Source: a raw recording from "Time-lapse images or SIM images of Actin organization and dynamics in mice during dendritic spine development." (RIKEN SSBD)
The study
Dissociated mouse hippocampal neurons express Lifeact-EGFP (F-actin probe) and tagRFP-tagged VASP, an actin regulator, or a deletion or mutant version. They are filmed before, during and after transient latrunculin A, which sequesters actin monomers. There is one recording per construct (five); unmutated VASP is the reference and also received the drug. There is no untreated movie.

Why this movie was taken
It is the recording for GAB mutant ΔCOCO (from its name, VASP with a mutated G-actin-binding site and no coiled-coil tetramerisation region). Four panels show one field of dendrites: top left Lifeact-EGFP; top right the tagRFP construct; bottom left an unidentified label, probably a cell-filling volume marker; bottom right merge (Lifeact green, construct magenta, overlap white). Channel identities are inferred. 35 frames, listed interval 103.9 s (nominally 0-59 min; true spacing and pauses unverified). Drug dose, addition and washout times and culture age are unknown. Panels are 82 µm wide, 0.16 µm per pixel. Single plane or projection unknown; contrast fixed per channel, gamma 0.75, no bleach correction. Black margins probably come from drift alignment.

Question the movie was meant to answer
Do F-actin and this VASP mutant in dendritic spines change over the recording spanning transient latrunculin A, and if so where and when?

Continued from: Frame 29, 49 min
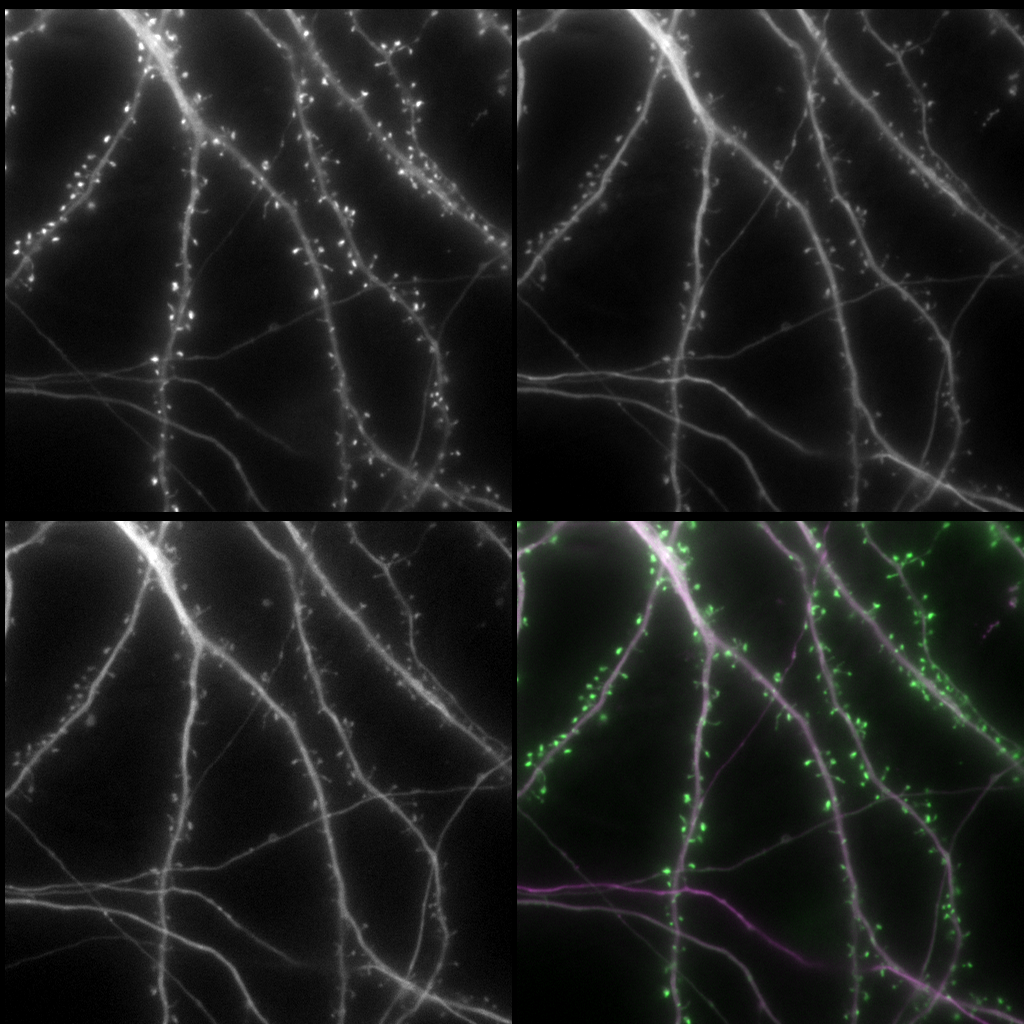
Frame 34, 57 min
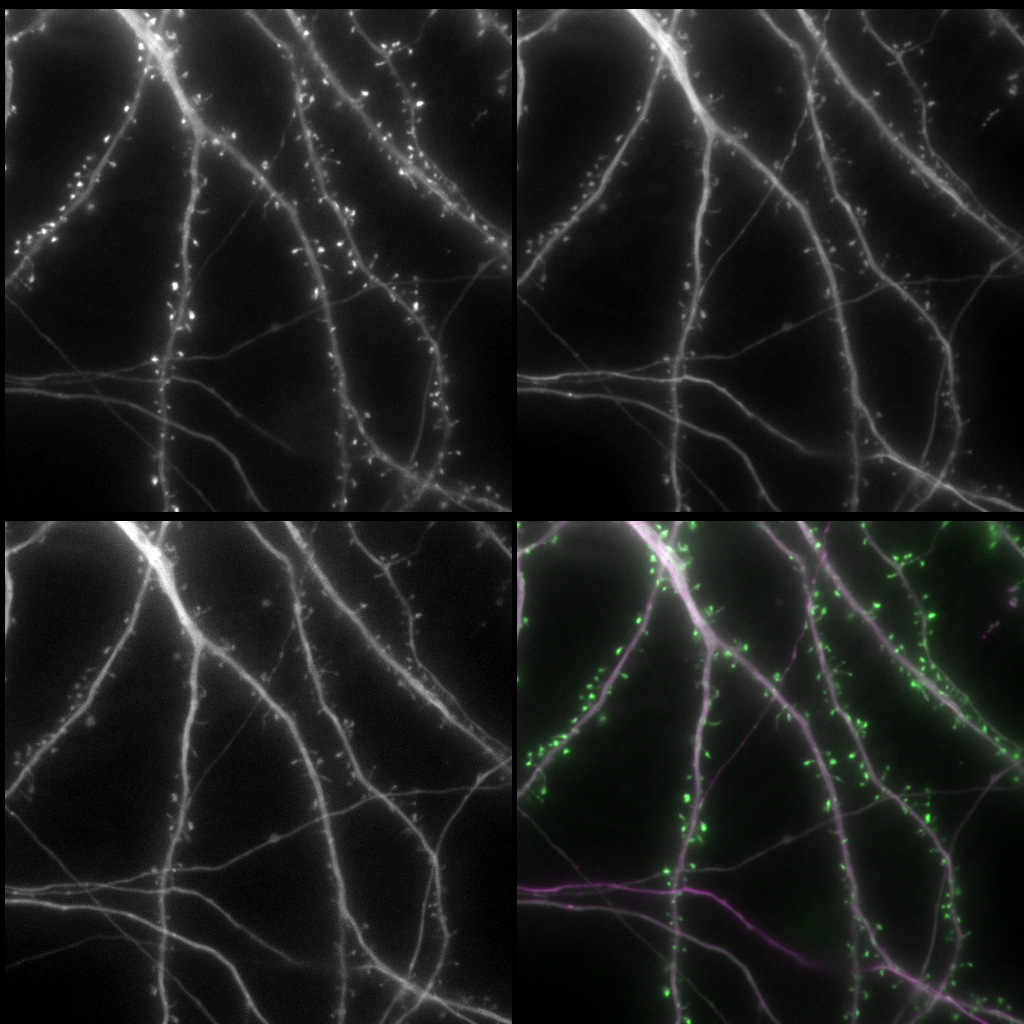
Spine F-actin holds most of its recovered level but begins to ease, about 25 minutes after regrowth began. From 49 to 57 min, heads along the spiny dendrites keep a clear Lifeact excess over their shafts at the same sites, with no new wave of growth or collapse. Clearly separated heads lose about 6-8% of their Lifeact, in about three quarters of cases, while Lifeact in the shafts and the presumed volume marker in both places stay nearly level. Because bound and free probe exchange, bleaching should dim shafts as well, and defocus should affect the other channels. A small net loss of head F-actin therefore fits better, probably as the earlier overshoot relaxes.

The ΔCOCO mutant still fills shafts and enters heads only modestly, slightly above the presumed volume marker. Sustained spine F-actin therefore does not require this mutant to concentrate there.

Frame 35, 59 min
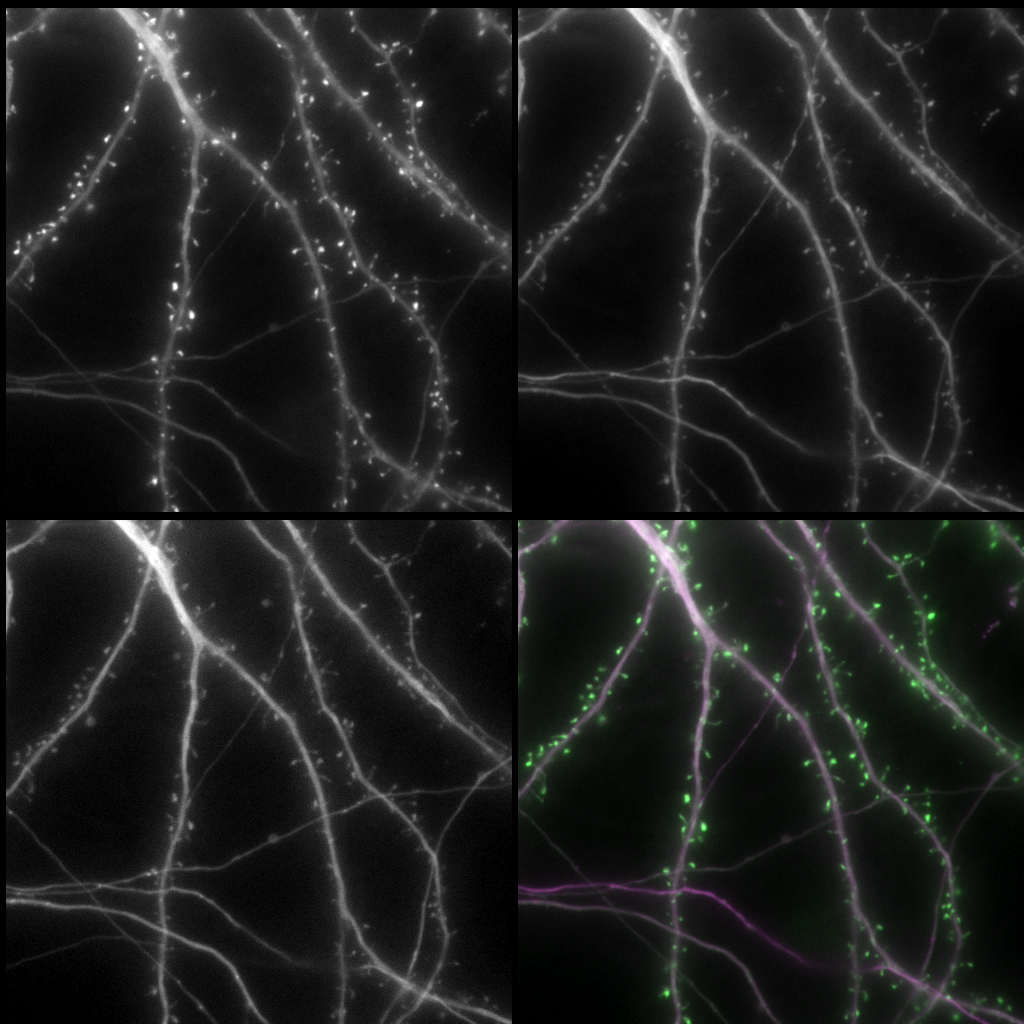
Spine F-actin stays close to its recovered level through the last interval. The same heads keep their Lifeact excess over the shafts, with slight further dimming that brings clearly separated heads, on average, back to their Lifeact level before the drug. The ΔCOCO mutant still fills shafts and enters heads only modestly, slightly above the presumed volume marker.

Across the recording, then, the change is far larger in the actin than in the mutant's distribution. Heads lose F-actin between about 3 and 7 min, stay depleted to 31 min, and regain it mostly between 31 and 38 min at surviving spine sites, while the lower-right dendrites need until about 49 min. Most heads overshoot a little and then ease back. Spine F-actin therefore depends on continued monomer supply, while spine position does not over this half hour. The mutant never shows Lifeact-like enrichment in heads. Its head signal falls and returns mainly with head volume, plus a roughly 10% excess that follows F-actin, which fits weak residual retention without tetramerisation and monomer binding. Endogenous VASP family proteins, formins or Arp2/3 probably drive the regrowth, but this movie cannot separate them.

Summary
Dendritic spines hold dense F-actin in their heads only while filaments gain monomers as fast as they lose them. At 0 min most heads show strong Lifeact excess over their shafts. Between about 3 and 7 min nearly all of them lose it while shafts gain Lifeact, as expected when latrunculin sequesters monomers and freed probe diffuses into the dendrite. Heads deflate at the same time, their volume-marker signal falling by about a third. Spines then stay depleted through 31 min, yet many persist as thin protrusions at the same sites, so adhesion and the postsynaptic scaffold probably hold them in place. F-actin returns abruptly at 33 min, at first often as elongated or crescent-shaped patches, and on most dendrites reaches its starting level by about 36 min, probably after washout. Heads re-expand with it and average about 13% more Lifeact than at the start by 38-42 min, then ease back to their starting level by 59 min. The lower-right dendrites recover more slowly, reaching about 90% only by 49 min. The ΔCOCO mutant fills shafts and enters heads modestly throughout, mostly following head volume.

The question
The movie answers this largely. Spine F-actin clearly changes: it is high at 0 min, nearly absent from heads at 7-31 min (see 16 min), largely restored by 35 min and sustained at 49 and 59 min. The change affects nearly all spiny dendrites but is concentrated in spine heads, with delayed recovery on the lower right. The ΔCOCO mutant changes much less. Its head-to-shaft ratio falls by about a third and returns, as the volume marker's does. Relative to that marker it drops from about 1.24 to 1.17 without F-actin and returns to about 1.27, a small F-actin-dependent part. Lifeact bleed-through is possible, but VASP lacking its actin-binding EVH2 domain shows no such drop in its own recording. In the recording of unmutated VASP the same ratio starts near 1.5, falls to about 1.25 and surges to about 1.9 as F-actin begins to return. ΔCOCO shows no such surge, yet its Lifeact recovers at least as fully (unmutated VASP: about 85%). With one recording each, unverified drug timing and no untreated field, this cannot show whether the mutant alters loss or recovery.

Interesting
1. Recovery differs between dendrites. By 40 min heads on most dendrites exceed their starting Lifeact, and those on a small upper-right branch reach about twice it, while lower-right heads stand at about 60%. Shafts stay equally sharp there, so I am fairly confident of the pattern, less of the cause: local drug exchange, surviving nucleators or synapse strength could set regrowth. Local perfusion and single-spine imaging in z-stacks, with PSD-95 labelling, would test these.

2. Spine position outlasts spine actin. Protrusions survive over 20 minutes of depletion and rebuild heads in place, with about 80% of initial heads having a recovered one within a micrometre (about 20% expected by chance). This suggests a structural memory in scaffold or adhesion. I am confident of the persistence, but not of the mechanism. Disrupting PSD-95 or N-cadherin during latrunculin should cause spine loss if they hold it, and labelling residual filaments would test for a stable actin core.

3. VASP seems to need tetramerisation or monomer binding to surge into spines as actin returns. Unmutated VASP accumulates in heads beyond volume before most F-actin is back, whereas ΔCOCO does not. I am moderately confident, with one recording each. Replicates at matched expression, with separate loss of the coiled coil and the monomer-binding site, would show which matters.

4. One smooth neurite stays rich in mutant relative to Lifeact throughout, and puncta in other smooth neurites appear to move. The first could be an axon from a neuron with different expression; the second suggests microtubule transport without spine actin. Confidence is low at this interval. Ankyrin-G staining and second-scale imaging with nocodazole would test these.

